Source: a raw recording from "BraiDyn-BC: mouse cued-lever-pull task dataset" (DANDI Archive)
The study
Water-restricted, head-fixed mice learn over 15 sessions to pull a lever with the right forelimb within 1 s of a tone and hold it for a water drop, while the dorsal cortex is imaged. The collection of 25 mice relates cortex-wide activity to movement and learning.

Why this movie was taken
It is one routine excerpt, not chosen for its content, from training day 3 of female VG1-GC#109 (VGluT1-Cre::Ai162, 119 days old), awake. Excitatory neurons express GCaMP6s, imaged through the intact skull; the signal is population calcium, not single cells. Left panel: blue-excited fluorescence, fixed contrast. Right panel: blue minus violet dF/F, against each pixel's 25th percentile in the clip, from -7.6% (black) to +38.9% (white); some blood-flow signal remains on vessels. Olfactory bulbs at top, visual cortex at bottom, left hemisphere on the left. 199 frames, 0 to 59.4 s, about 0.3 s apart, each averaging 9 raw frames, so faster changes are blurred. Motion-corrected by the authors; scale not recorded. Tones (0.2 s): 3.8, 8.3, 12.7, 17.2, 21.7, 26.2, 31.2, 35.7, 40.5 and 50.8 s; only the 40.5 s tone was rewarded (water at 41.3 s). Lever pulled 41.3-45.3, 45.9, 46.8 and 53.7-59.4 s; licks occur throughout, longest at 40.7-46.0 and 50.3-59.4 s.

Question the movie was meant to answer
How, if at all, does activity across the dorsal cortex vary with tones, lever pulls, licking and body movement early in training?

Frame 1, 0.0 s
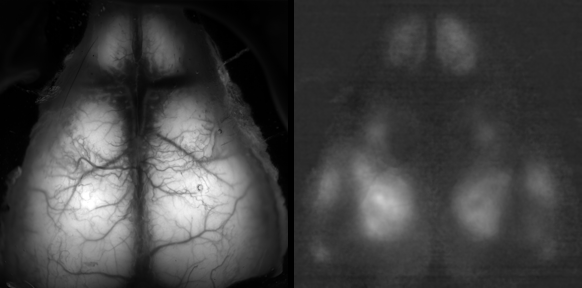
The dorsal cortex of an awake mouse is being read out through the population calcium of its excitatory neurons. When these cells fire, calcium enters through voltage-gated channels and NMDA receptors and binds GCaMP6s, whose fluorescence outlasts the spikes by about a second. Each pixel therefore sums many cell bodies, dendrites and axons, weighted toward superficial layers. Motor areas lie anteriorly, somatosensory areas centrally and laterally, and visual cortex posteriorly, linked by long-range, callosal and thalamic loops. The clip tests how tones, licks, body movement and pulls engage this network on day 3, when the tone-pull association is probably still weak.

The cortex is already active in a patterned way, before any tone or pull. Excitatory activity is raised in paired central patches, probably limb and trunk somatosensory cortex, stronger on the left, with weaker paired lateral patches and modest signal in the olfactory bulbs. Medial frontal and most posterior visual cortex sit near their baseline. The near mirror symmetry fits callosal coupling or shared bilateral input. Spontaneous body or limb movement could drive this pattern, with sniffing perhaps contributing in the bulbs, but a single frame cannot separate movement from internally generated activity or the decay of an earlier event.

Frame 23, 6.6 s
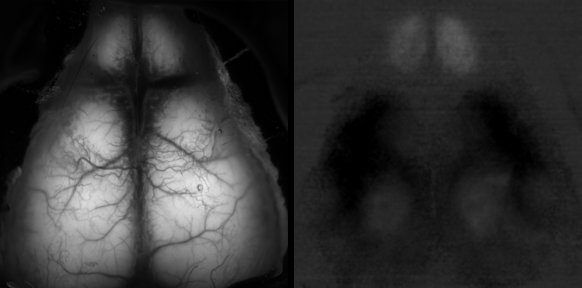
The sensorimotor cortex stays active for about five seconds while the mouse licks and shifts its body, then falls abruptly into a quiet state. Excitatory cells in the paired hindlimb/trunk patches wax and wane together, fading to a low at 3.9 s, around the 3.8 s tone, and recovering by 5.4 s. This gives no clear tone-locked response, and no pull is recorded, consistent with the tone still having little hold over this network on day 3.

Between 5.4 and 6.6 s these patches lose most of their signal. Lateral frontal and orofacial-forelimb sensorimotor cortex falls below its usual low level, seen as a dark bilateral band. The raw fluorescence dims too. The lick bout ends at 5.8 s and the load sensor drops from 1.3 to 0.4 of its session average, so the likeliest cause is that movement and its sensory feedback pause, letting firing stop nearly together while GCaMP6s releases its calcium. Shared inhibition or an arousal shift could contribute, and residual blood-flow signal may deepen the trough. The olfactory bulbs fade more slowly, losing about half their signal but staying above baseline, perhaps because sniffing slows later.

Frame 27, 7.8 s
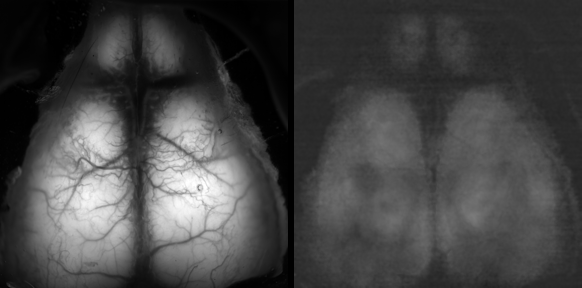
The cortex leaves its quiet state in a fast, ordered wave of excitation that begins before the 8.3 s tone and without a recorded pull, but as a lick bout starts (7.7-8.6 s). The trough deepens slightly to 6.9 s and starts to lift by 7.2 s. At 7.5 s excitatory cells in paired medial frontal motor cortex are active, more strongly on the left, together with a left lateral patch, probably whisker somatosensory cortex, and paired strips of retrosplenial cortex along the midline. By 7.8 s nearly the whole dorsal cortex has joined, including the lateral orofacial-forelimb band that had been darkest, and raw fluorescence rises too.

Motor and midline areas leading sensory ones suit a self-initiated lick, perhaps with whisking, after which mouth and body feedback and arousal-linked neuromodulators recruit the rest. The first lift comes before the lick sensor is touched, as movement preparation would predict, although averaging blurs the exact lead. A spontaneous arousal event that also releases licking would look similar. The rise is too quick to be mainly blood flow. The olfactory bulbs are still fading from their earlier level, so they do not join the wave at its start.

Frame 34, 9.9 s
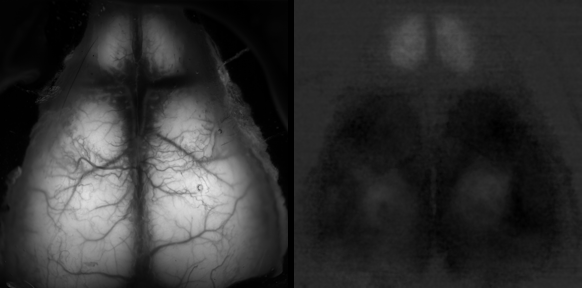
The burst narrows from a cortex-wide wave to a body-map pattern, then collapses. Medial frontal motor cortex, an early leader, is already fading by 8.1 s, while the paired hindlimb/trunk patches strengthen, especially on the right. By 8.4-9.0 s activity runs from these patches through probable forelimb to orofacial somatosensory cortex, sparing a posterolateral wedge, probably whisker cortex. Licking is recorded until 8.6 s, so this motor-to-sensory order fits a self-initiated mouth and body movement followed by touch and proprioceptive feedback.

The 8.3 s tone falls within this sequence without an obvious new cortical focus. Olfactory bulb activity climbs from about 8.1 s to 9.0 s, roughly a second behind the cortical wave and starting before the tone, so the tone is not needed to explain it; sniffing that accompanies licking is one possible drive.

From 9.0 to 9.9 s, once licking has stopped, most of the cortex falls silent, leaving faint limb patches. This repeats the 6.6 s shutdown, which also followed the end of a lick bout, and supports lost movement feedback as its cause; lower arousal or delayed blood-flow residue could deepen it. The bulbs are still active but now declining.

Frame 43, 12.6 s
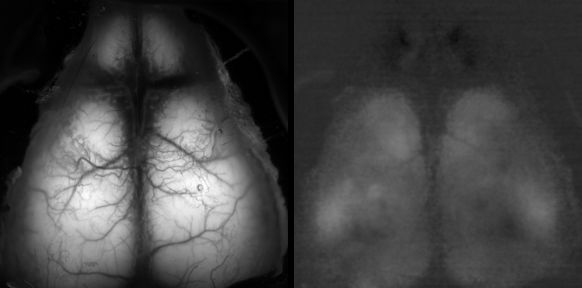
The cortex comes out of its silence through a probable whisker sensorimotor network, rather than the limb areas that dominated before. At 10.2 s excitatory cells in paired medial frontal cortex, probably including whisker motor cortex, are already active. Posterolateral patches, probably barrel cortex, then take turns: the right stands out at 10.5-10.8 s, the left at 11.4-11.7 s, and both by 12.0-12.3 s. The limb areas stay quiet, and so does the animal: no licks are recorded and the load sensor reads 0.1 of its session average from 10 to 12 s, the lowest of the clip. This alternation in a still body argues against one shared arousal signal and suggests side-specific drive, perhaps uneven whisking or contact, since each barrel cortex receives opposite-side whisker input. Spontaneous activity in the linked motor-barrel circuit could do the same.

At 12.3 s activity is still confined to frontal and barrel cortex; by 12.6 s excitation has spread across nearly the whole cortex. This jump coincides with the first lick of a new bout (12.6 s), and its averaged frame could also include the 12.7 s tone, so movement and sound cannot be separated here. The olfactory bulbs fall below baseline by 11.1 s, about a second after cortex did, and stay low.

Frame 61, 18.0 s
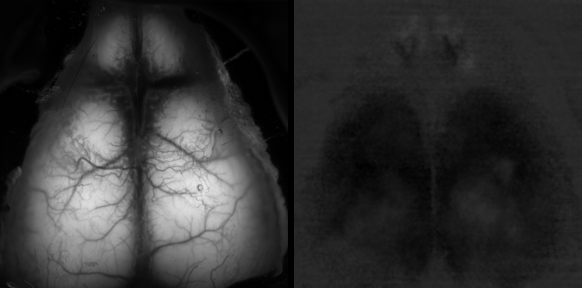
The cortex repeats its earlier sequence: broad excitation narrows to the body map, then gives way to silence, with two small rebounds on the way. By 13.5 s medial frontal cortex has faded while the paired hindlimb/trunk patches surge, with arms through probable forelimb and orofacial cortex. The probable barrel fields, leaders at 12.6 s, return to baseline by 15.3 s. Licking (12.6-13.6 s) and continuing body movement (about 0.8-0.9 of the session average) fit mouth, limb and trunk feedback, and no pull is recorded. The left limb patch is stronger at 14.4 s, but the right outlasts it, perhaps through uneven limb use.

The patches wane over about three seconds. At 16.2-16.5 s excitatory cells in the orofacial bands are active again, as a new lick bout begins (16.1-17.2 s), fitting mouth movement. A second brief rise at 17.4 s spans the limb patches, orofacial bands and posterior cortex, just after the 17.2 s tone. A small tone-evoked movement or arousal could explain it, but so could the last licks. By 18.0 s most of the cortex is well below baseline, again after licking ends.

The olfactory bulbs rise from 12.9 s, after the cortical wave, peak at 14.7 s and have largely faded before the 17.2 s tone, which produces no bulb response.

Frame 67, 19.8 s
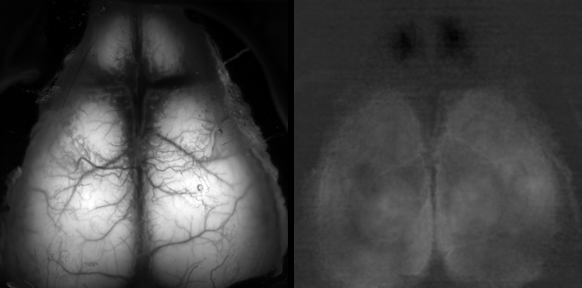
The cortex stays silent for about another second, then is re-excited in the same order as at 7.5-7.8 s. The silence is not uniform. At 18.6 s excitatory cells in paired anterolateral frontal patches, probably tongue-jaw premotor cortex, become active and fade by 18.9 s. No lick contact is recorded between 17.2 and 19.7 s, so this could be a mouth movement that missed the spout, a lick prepared but not made, or spontaneous firing. Meanwhile the last limb patches shut off, and by 19.2 s lateral and central sensorimotor cortex reaches its deepest trough, while medial frontal cortex is spared.

At 19.5 s medial frontal motor and retrosplenial cortex lead, with a right probable barrel patch, and by 19.8 s nearly the whole cortex has joined. This starts over 2 s after the 17.2 s tone, with no pull, but at the start of a lick bout recorded from 19.7 s. Medial hubs leading after deep silence therefore fit preparation and onset of self-initiated licking with arousal; a spontaneous brain-state switch that also triggers licking is an alternative. The olfactory bulbs fall below baseline from 18.6 s, trailing the earlier cortical shutdown, and are still low when cortex rises.

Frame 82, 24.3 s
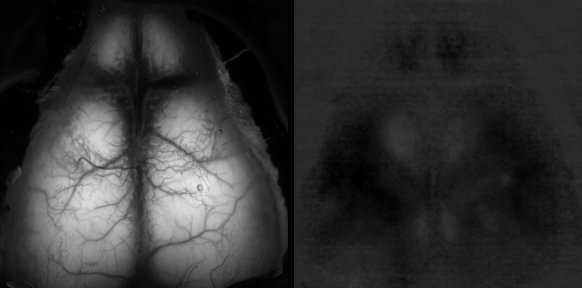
The cortex runs several bursts within one long lick bout (19.7-22.3 s), then falls silent. By 20.4 s the broad wave has narrowed to the hindlimb/trunk patches and the lateral forelimb-orofacial band while medial frontal cortex fades, the same handover as before. At 20.7 s, however, excitatory cells in both anterolateral frontal areas and in sharp lateral foci at the front of the probable barrel fields fire together, with medial frontal cortex rejoining. No tone is near, so a self-generated mouth-whisker movement during licking is a likely cause. By 21.3 s the lateral band is dark and only the limb patches persist, more strongly on the right.

A third burst re-engages the band and limb patches on both sides from 21.9 s, peaking near 22.2-22.5 s without prominent medial frontal activity. It begins just after the 21.7 s tone, so a tone-evoked startle or postural response is possible, but the mouse is already licking and no pull follows. The olfactory bulbs had recovered by 21.3 s, so the tone did not start their rise.

By 23.4 s, about a second after licking stops, activity collapses, the right limb patch lasting longest. At 24.3 s medial frontal cortex, mainly left, and faint retrosplenial patches stand out from deep silence, resembling the start of earlier waves.

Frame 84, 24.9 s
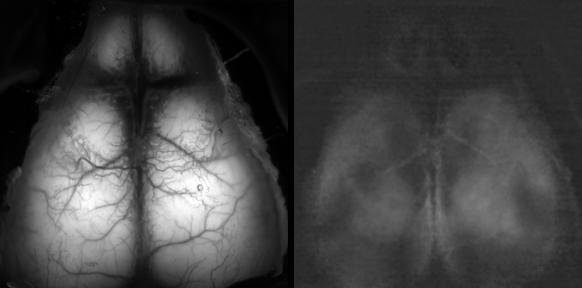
The cortex wakes from deep silence through another fast, ordered wave, as the medial frontal and retrosplenial activity at 24.3 s suggested. At 24.6 s excitatory cells in right central and posterolateral somatosensory cortex, probably trunk/hindlimb and the barrel-field edge, join the retrosplenial strips, while left lateral cortex is still dark. By 24.9 s both limb/trunk patches and both lateral forelimb-orofacial bands are active, the right limb patch most strongly, and medial frontal cortex no longer stands out.

This starts over 2 s after the 21.7 s tone and before the 26.2 s one, with no pull, but together with a lick bout that begins at 24.3 s. Self-initiated licking, with body movement and arousal, is therefore the likeliest trigger; most of the cortex joins only after the first contact, which fits feedback spreading from the movement. The right-sided lead suggests uneven body or whisker input, with callosal or bilateral drive then engaging the left, but this is a guess. The sharp midline edges may include sinus blood-flow signal. The olfactory bulbs rise from below baseline to near it, slightly behind cortex.

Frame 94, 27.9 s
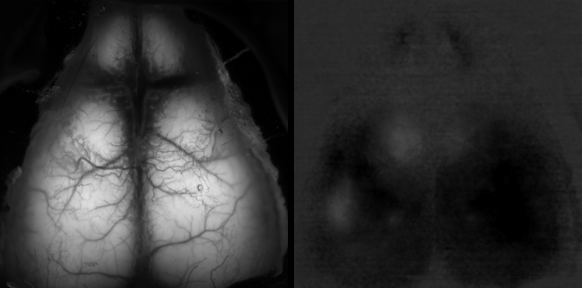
The cortex again passes from broad excitation to the body map to silence, but the mouth-limb circuit is briefly re-engaged on the way. By 25.5 s medial frontal cortex has faded and the hindlimb/trunk patches dominate, the right more strongly, while licking continues to 25.8 s. Visual cortex is modestly raised through 26.4 s, as locomotion or arousal can do in other mice. The forelimb-orofacial band weakens by 25.8 s, then brightens on both sides at 26.1-26.4 s, around the 26.2 s tone. No lick contact is recorded here, so a tone-evoked startle, orienting twitch or attempted mouth movement is possible; the rise is only 3-4% and no pull follows, so spontaneous movement fits as well.

By 27.0 s most excitatory cells fall quiet, about a second after licking ends, leaving small paired foci at the posterior limb patches, perhaps trunk or parietal cortex. By 27.9 s, with little body movement recorded (0.3 of the session average), left medial frontal and probable left barrel cortex are active together while the right hemisphere stays deeply silent, supporting a side-specific whisker motor-sensory loop. The olfactory bulbs rise before the tone, then drop below baseline by 27.9 s, trailing the cortical decline.

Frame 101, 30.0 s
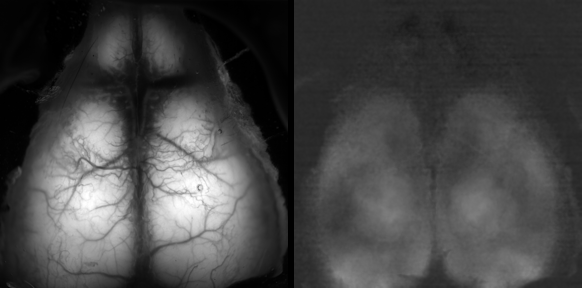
The cortex starts a wave that fails within about a second, then succeeds on a second attempt that comes with licking. At 28.2 s excitatory cells in medial frontal cortex are active on both sides, left more strongly, while the lateral sensorimotor bands reach deep silence. By 28.5 s activity is cortex-wide, and by 28.8 s the right limb patch begins to emerge as frontal activity fades; anterolateral frontal cortex is last to stay active, at 29.1 s. By 29.4 s most of the cortex is below baseline again. No lick is recorded, so a broad wave does not require one; a small twitch, an unfinished movement or an arousal fluctuation may have brought no sustained feedback.

The second rise, at 29.7 s, lacks a clear frontal lead, so that order is not obligatory, although averaging could hide it. It coincides with a short lick bout (29.6-29.8 s). Vessel outlines flash along the midline, probably from slight brain motion or blood-flow residue, hinting at body movement. By 30.0 s both limb patches, the lateral bands and posterior visual cortex are active, fitting movement feedback plus arousal. Neither rise follows a tone closely, and no pull is recorded. The bulbs stay below or near baseline, lowest at 28.2-28.5 s.

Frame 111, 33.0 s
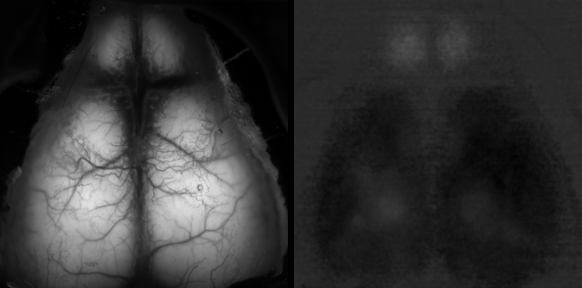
The cortex gives its most suggestive tone-linked response so far, inserted into the usual decline to silence. By 30.6 s the hindlimb/trunk patches dominate, the left more strongly, and by 30.9 s the orofacial band is fading while frontal and far lateral cortex are deeply quiet. Within the averaged frame at 31.2 s, which includes the 31.2 s tone, excitatory cells in both frontal motor areas and in sharp lateral foci become strongly active, peaking at 31.5 s. These foci lie in the anterior part of the probable barrel fields rather than in clearly auditory cortex, though secondary somatosensory cortex at the curved edge could contribute.

The rise appears before the lick contacts recorded at 31.4-31.6 s, so the tone could have triggered a whisker, orienting or lick movement; in other mice, tones evoke brief whisker movements much like spontaneous ones (PMC13326863). However, nearly the same map appeared at 20.7 s during licking without a tone, so a self-initiated mouth-whisker movement that happened to coincide remains plausible, and no pull follows. Body movement is high for this period, and vessel outlines brighten too.

By 32.1 s these foci fade to limb and orofacial activity, and by 33.0 s most cortex is silent. The bulbs, left-biased before the tone, become active on both sides by 32.1 s, after the cortex, and stay so.

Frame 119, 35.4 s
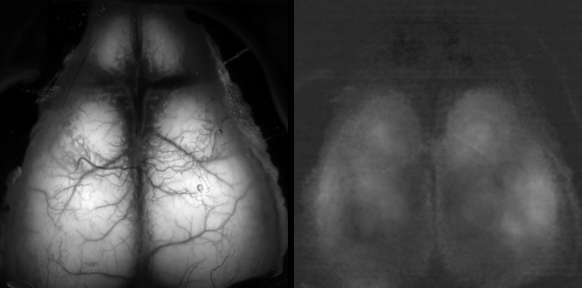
The cortex leaves silence through the probable whisker sensorimotor network again, this time with the right hemisphere dominant. The trough is deepest at 33.3 s, especially in right frontal and lateral sensorimotor cortex. By 33.9 s excitatory cells in medial frontal cortex and both probable barrel fields are active, with weaker retrosplenial signal. At 34.5 s the left side has faded, leaving right medial frontal and right barrel patches active together while the limb areas between them stay quiet. This mirrors the left-sided pairing at 27.9 s and strengthens the case for a same-hemisphere motor-barrel loop, probably engaged by left-whisker movement or contact, though spontaneous coupling would look similar. No lick is recorded during this phase.

From 35.1 to 35.4 s excitation spreads to both frontal areas, both lateral bands and, weakly, the limb patches, as a short lick bout begins (35.2-35.6 s). The mouth movement and accompanying arousal probably broaden the activity. This build-up precedes the 35.7 s tone and no pull is recorded, so neither started it. The olfactory bulbs switch from active to below baseline between 33.3 and 33.9 s, following the cortical silence with about the same delay as before, and are only beginning to recover at 35.4 s.

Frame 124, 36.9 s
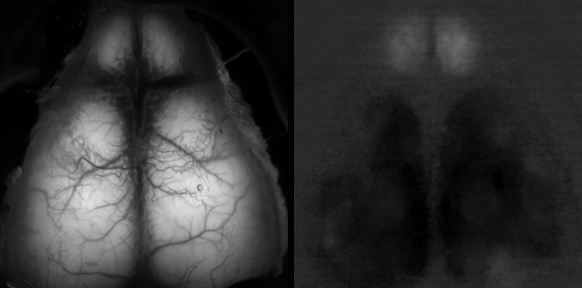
The cortex finishes its wave in the mouth-forelimb circuit and then shuts down in under a second, a reversal of the usual order. At 35.7 s excitation is broad, strongest in the left limb area and a right posterior somatosensory focus. By 36.0 s medial frontal cortex has faded, and excitatory cells in both lateral forelimb-orofacial bands are most active. These bands, especially a right lateral focus, outlast the limb patches through 36.3-36.6 s. The recorded licks (35.2-35.6 s) end just before this, so mouth feedback and slow sensor decay explain part of it; a jaw or forelimb movement after the 35.7 s tone that missed the spout is also possible, but the wave was already under way and no pull follows.

By 36.9 s nearly all cortex is deeply silent, the short burst suggesting little sustained limb or trunk feedback; body movement is also low from 36 s (0.3 of the session average). Right posterior visual cortex stays slightly active, for unclear reasons.

The olfactory bulbs swing from below baseline at 35.4 s to clearly active by 36.0 s, peaking around 36.3-36.6 s. The same delayed rise followed earlier cortical waves whether or not a tone was near, so sniffing linked to licking, or another slow drive, is a simpler explanation than a tone-evoked sniff.

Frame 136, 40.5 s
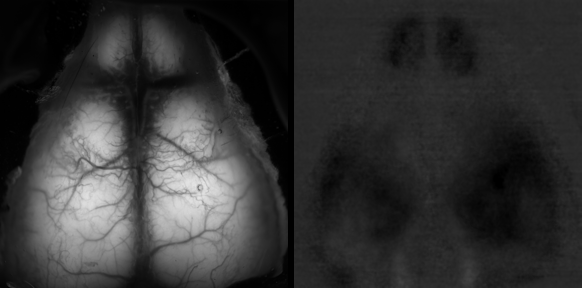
The cortex stays in a quieter state for over three seconds, with two partial activations that never become a full wave. By 37.5 s excitatory cells in medial frontal cortex, both probable barrel fields and posterior visual cortex are modestly active. This fades into lateral sensorimotor silence at 38.7 s. The second rise is stronger: medial frontal cortex leads on both sides at 39.0 s, joined at 39.3 s by left probable barrel and weak retrosplenial signal, and by 39.9 s activity extends into anterolateral frontal cortex.

The hindlimb/trunk patches stay comparatively dark throughout, so frontal-barrel activity does not oblige the body map to follow. The animal is nearly still: no lick is recorded from 35.6 to 40.7 s and the load sensor reads 0.2-0.3 of its session average. Whisking without much limb or trunk movement could explain the pattern, as could spontaneous activity in the same circuit.

By 40.5 s this has subsided, leaving faint paired posteromedial patches, probably retrosplenial or medial visual cortex. The rewarded tone thus arrives during low sensorimotor activity and little movement; any response may be too early to see. The olfactory bulbs fall below baseline by 38.1 s, after the cortical shutdown, and remain there, with no lasting rise after these partial activations.

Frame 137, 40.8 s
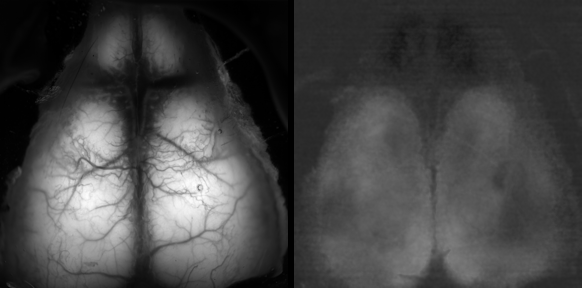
The cortex leaves its low state within one averaged frame of the rewarded tone, with excitatory cells becoming active across both hemispheres and raw fluorescence making its largest single-frame jump of the clip so far. This is the cleanest tone-linked onset so far, because sensorimotor cortex was quiet at 40.5 s rather than already climbing, and the mouse had been nearly still. The rise also precedes the 41.3 s pull and water, so neither pull feedback nor reward can have started it.

Activity is strongest in paired retrosplenial and probably medial visual cortex, where faint foci were already present, and is also high in anterolateral frontal cortex and left forelimb cortex. Medial frontal cortex rises in the same frame but only about half as much as retrosplenial cortex, so it does not lead here as in many earlier waves, while probable right barrel cortex remains low. The breadth suggests tone-triggered arousal together with lick or forelimb preparation. However, licking begins at 40.7 s and earlier toneless lick bouts also opened with broad waves, so averaging cannot separate hearing from mouth movement, and a coincidental spontaneous wave remains possible. The olfactory bulbs stay below baseline, as expected if they trail cortex by about a second.

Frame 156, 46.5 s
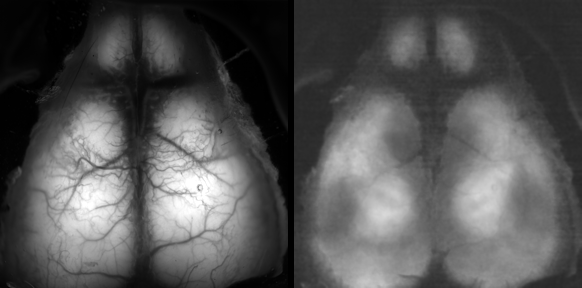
The cortex turns the broad wave of 40.8 s into strong body-map activity as the mouse pulls, drinks and licks. By 41.7 s excitatory cells in the hindlimb/trunk patches, probable forelimb cortex and orofacial bands are highly active, while medial frontal cortex recedes and probable barrel cortex stays low. The left limb-forelimb area is slightly stronger, as right-forelimb use predicts, but a left bias also appeared earlier without pulls and both sides respond, so posture and licking probably contribute. The load sensor rises to 1.3-1.5 of its session average and stays there, so whole-body movement accompanies the pull.

During the hold, activity contracts without falling into the usual silence. By 44.7 s it is confined to limb patches, lateral orofacial foci and small paired frontal foci, perhaps tongue-jaw or forelimb motor cortex. Continued body movement and licking probably sustain this, while a steadier forelimb gives less changing feedback; adaptation is another possibility.

A second surge spans the 45.3 s release, starting in frontal and orofacial cortex, and by 46.5 s the limb patches and visual cortex are stronger still, fitting renewed movement plus arousal. The olfactory bulbs recover by 41.4 s, dip at 42.0 s and then climb, perhaps through sniffing.

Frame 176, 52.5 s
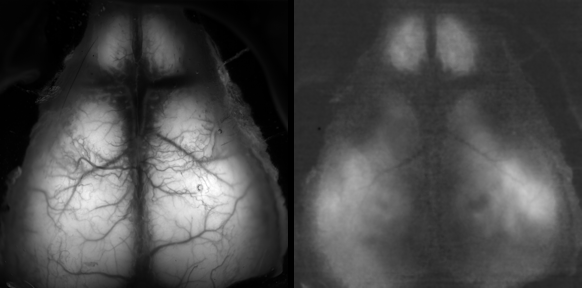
The cortex moves from limb-centred activity through a strong self-initiated burst to a more whisker-like pattern. After the brief 46.8 s pull, visual cortex stays strongly active and a probable right barrel patch brightens at 47.1-47.7 s, before activity contracts by 48.6 s mainly to the hindlimb/trunk patches. By 49.2-49.5 s nearly the whole cortex is active and the bulbs brighten too. This precedes both the long lick bout (50.3 s) and the 50.8 s tone, with no pull, but falls in the period of strongest recorded body movement (48-50 s, 1.8 times the session average). By 50.4 s frontal activity is falling, while limb and forelimb areas stay intense on both sides, most on the left, where the limb signal reaches the top of the displayed range. Vigorous limb and trunk movement and its feedback, probably with arousal, explain this best.

By 51.6 s activity is declining, with no clear tone-evoked surge. At 52.5 s body movement has dropped to 0.4 and the limb patches are dim, while the probable barrel fields and adjoining forelimb cortex, especially on the right, now dominate, with weak medial frontal signal. This supports a whisker-forelimb network separable from the trunk map. Anterolateral frontal cortex goes dark despite recorded licking, unless the sensor is registering sustained spout contact.

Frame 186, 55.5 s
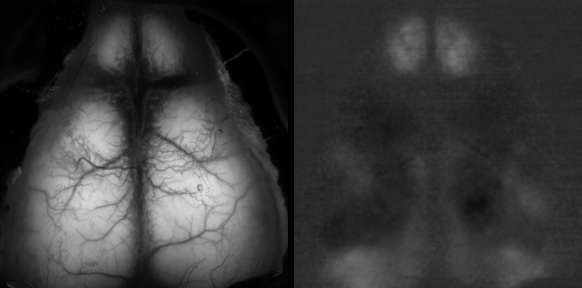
The mouse begins a long pull at 53.7 s, but its cortex responds only locally and then falls quiet. Lateral somatosensory activity first drops to smaller foci at 53.1 s, then recovers by 53.4 s, before the recorded pull, and is strong through 54.0-54.6 s. The left focus lies further forward, perhaps in forelimb or anterior barrel cortex, and could reflect preparation for and feedback from right-forelimb movement. The right focus remains in probable barrel cortex, so whisking is an alternative.

The hindlimb/trunk areas stay dim, unlike during the rewarded pull. The load sensor reads only 0.4 of its session average here against 1.3-1.5 then, so whole-body movement, more than lever position, probably drove that larger response; drinking and arousal may have added to it.

By 55.5 s sensorimotor cortex is largely silent although pulling and licking are still recorded, consistent with a static hold and perhaps with the tongue or face resting on the spout. Visual cortex, rising since 54.0 s, and faint retrosplenial strips remain active, perhaps as a separate posterior network. The olfactory bulbs fade slightly.

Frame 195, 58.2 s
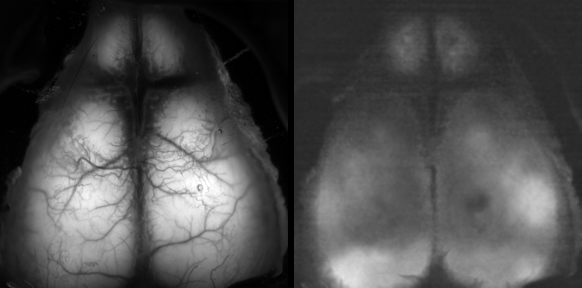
The cortex runs its posterior visual and whisker sensorimotor networks separately while the lever stays pulled and licking continues. At 55.8 s excitation briefly spans both hemispheres, strongest in visual cortex. By 56.4 s sensorimotor activity has largely collapsed, yet visual cortex remains strongly active, especially on the left, and it is still raised at 57.0 s when frontal and lateral areas are deeply silent. This supports the separate posterior network suggested earlier. Visual input or eye movement could sustain it; locomotion is unlikely, with the limb areas quiet and the load sensor near 0.3 of its session average.

At 57.3-57.6 s a right probable barrel focus and a small right frontal focus reappear together, before broad excitation by 58.2 s, when that barrel area is intense. This again suggests a same-hemisphere whisker loop, perhaps joined by arousal. The hindlimb/trunk areas of both sides lag behind it, at about 9% when the right barrel area reaches 26%. With no tone and no recorded lever change, neither explains these swings. The olfactory bulbs fade but stay active, probably as sniffing eases.

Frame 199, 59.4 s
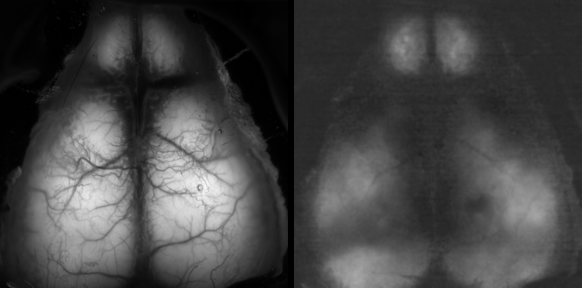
The cortex completes a whisker-centred burst and begins to quiet, with the lever still pulled and licking recorded. At 58.5 s excitatory cells in right probable barrel cortex peak and the left counterpart joins, so the side-specific activity becomes bilateral, perhaps through callosal drive or two-sided whisking. By then activity also reaches probable orofacial-forelimb cortex and extends toward frontal motor cortex, and all of it weakens by 59.4 s. Midline cortex, including retrosplenial areas, falls lowest, while visual cortex fades more slowly. The hindlimb/trunk patches rise only to about 13% on both sides, against 35% in right barrel cortex, consistent with little limb or trunk feedback during the hold and with the low recorded body movement.

The olfactory bulbs dip at 58.5 s and then climb as cortex declines, again about a second behind the cortical burst, perhaps through renewed sniffing.

Across the clip, recorded body movement and lick onsets explain more activity than tones or lever position: limb-area activity rises and falls with the load sensor, whereas the frontal-barrel and visual patterns follow it only weakly. The rewarded trial gave the clearest task-linked response, but one trial cannot separate tone, licking and pull.

